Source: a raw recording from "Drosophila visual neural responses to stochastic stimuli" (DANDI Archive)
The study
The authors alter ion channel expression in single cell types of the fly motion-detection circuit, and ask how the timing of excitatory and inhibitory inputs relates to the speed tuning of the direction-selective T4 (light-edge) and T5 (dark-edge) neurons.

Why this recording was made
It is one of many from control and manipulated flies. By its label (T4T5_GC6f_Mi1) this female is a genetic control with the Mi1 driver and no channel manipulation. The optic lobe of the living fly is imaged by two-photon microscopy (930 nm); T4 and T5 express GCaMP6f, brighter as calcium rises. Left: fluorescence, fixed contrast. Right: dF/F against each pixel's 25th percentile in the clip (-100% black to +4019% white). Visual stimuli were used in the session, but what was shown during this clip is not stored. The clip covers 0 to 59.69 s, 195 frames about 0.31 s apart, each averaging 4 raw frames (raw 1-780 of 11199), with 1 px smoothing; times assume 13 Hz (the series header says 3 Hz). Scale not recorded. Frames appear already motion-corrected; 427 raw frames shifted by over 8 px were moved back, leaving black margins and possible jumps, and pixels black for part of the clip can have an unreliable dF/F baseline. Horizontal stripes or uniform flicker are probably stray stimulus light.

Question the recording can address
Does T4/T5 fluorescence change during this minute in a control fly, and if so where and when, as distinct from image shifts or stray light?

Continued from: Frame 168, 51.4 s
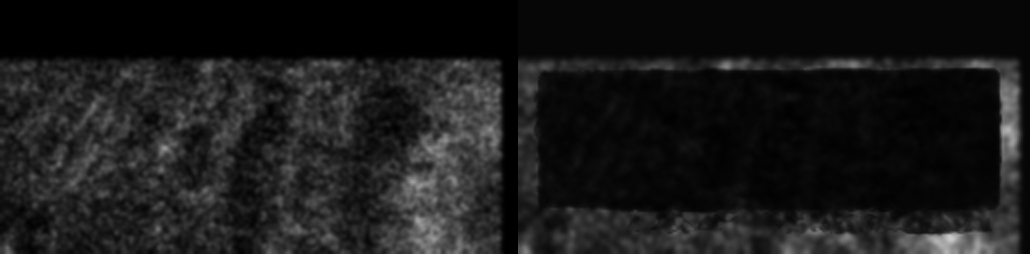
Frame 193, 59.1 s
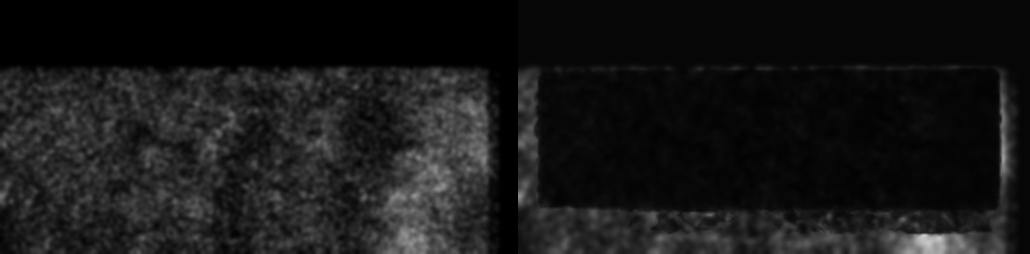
T4 and T5 end the minute near resting calcium, with no clear local transient in these last eight seconds. A few beads, probably varicosities, stay in roughly the same places from 51.4 to 55.4 s. They stand out slightly more at 52.6 s, but with barely any dF/F, so labelled terminals seem to remain near the plane without taking up much calcium. Both strips reach their lowest level of the clip at about 54–56 s.

The parallel neurites beyond the farther strip fade by 53.8 s while these beads persist, so a small tilt or depth change is likely. Texture in both strips blurs at 56.6 s. Beads sharpen at 57.8 s as displacement crops the margins, then soften by 59.1 s, which favours movement. A slow rise begins around 57 s and is spread over strips, dark gaps and neurites alike, so diffuse light or movement explains it better than calcium in particular terminals. The shrinking high-dF/F border reflects cropping, not silencing.

Across the minute, the strips responded at 12–15 s and 32–35 s, and neighbouring arbors at about 25 s and 45–46 s. Two other control flies brighten at these same times, so visual drive is likely even though the stimulus is not stored. The densely labelled band has meanwhile dimmed by about a fifth since the start, perhaps from bleaching or a slow drift in depth.

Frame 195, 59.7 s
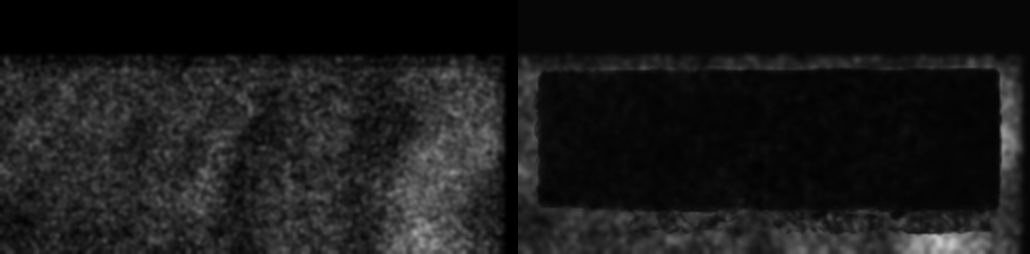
T4 and T5 finish the clip near resting calcium, with no response separable from movement. In the strip of arbor farther from the densely labelled band, one compact bead, probably a varicosity, stands out at 59.4 s and is lost by 59.7 s, with barely any dF/F change. Brief calcium entry into a single terminal is possible, but GCaMP6f would usually leave a decaying tail over a few such frames, and straight-edged steps in the band at 59.4 s show that displaced frames were averaged together, so a passing glimpse of another plane is more likely.

By 59.7 s the strip is a faint, diffuse trace beside a more continuous dark gap, while the band keeps similar overall brightness. This fits a shifted or blurred plane rather than a change in activity across the population. Realignment also uncovers neuropil along two margins, whose high dF/F again reflects an unreliable baseline, not T4/T5 activation.

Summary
T4 and T5 compute motion by comparing inputs from neighbouring points in space: T4 reads light edges in the medulla, T5 dark edges in the lobula, and both send axons to the lobula plate. From other work, Mi1 excites T4. In this control, the T4/T5 arbors were quiet until about 12 s. Bead-like varicosities in two strips beside a dark gap then rose to more than three times their earlier signal, peaked at 12.9 s and lost about three quarters of the rise by 15.7 s. At 24.9–25.8 s different arbors, beside the strips, lit up. The strips responded again at 32.6–34.8 s, with a small second rise at 36.6 s, and arbors next to the nearer strip responded at 44.9–46.5 s. Activity travelled along the strips, in one direction at 12–14 s and in the opposite direction at 33–34 s. A densely labelled neighbouring band brightened by about a third during the first response and a fifth during the second, more slowly or weakly than the strips, and dimmed by about a fifth over the minute. The brain also moved repeatedly, and some small flickers of single beads are probably focus changes.

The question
Yes, T4/T5 fluorescence changed, chiefly in the two strips at 12–15 s and 32–35 s and in neighbouring arbors near 25 s and 45–46 s. During the decay from 13.5 to 16.3 s and the response from 32.9 s the tissue held still and beads changed in place, so sideways image shifts do not explain them; depth changes cannot be fully excluded. The dark gaps brighten slightly from about 12 to 25 s and 33 to 46 s, and the darkest tissue of two other control flies does the same, so some stray stimulus light is probably present, but it is far weaker than the local responses. Those two flies also brighten locally at about 12, 25, 33 and 45 s. A response to a shared visual stimulus is therefore likely, although the stimulus is not stored. Border dF/F is unreliable, and this clip alone cannot address speed tuning.

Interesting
1. Activity swept along both strips in about two seconds and reversed between the first and third responses; another control fly did the same. An edge crossing the fly's view, recruiting neighbouring columns in turn, would explain it. Confidence is fairly high for the sweep, moderate for its cause. Matching the recording to the stimulus log would test it.

2. The arbors active near 25 and 45 s lie beside those active at 12 and 33 s, and diffuse light rises around the first and third responses and falls around the others. T4 may be answering a brightening display and T5 a darkening one, or layers tuned to opposite directions, which lie side by side in the lobula plate (PMC7069908), may be taking turns; a depth change is also possible. Confidence is low. Separate T4 and T5 labels, with light and dark edges in each direction, would decide.

3. The dense band peaked about a second after the strips and fell more slowly. It could hold a compartment with weaker, slower calcium, or receive scattered light from the strips. The delay is clear, its cause uncertain. Ratiometric volumetric imaging with a calcium-insensitive label would separate calcium from light and movement.

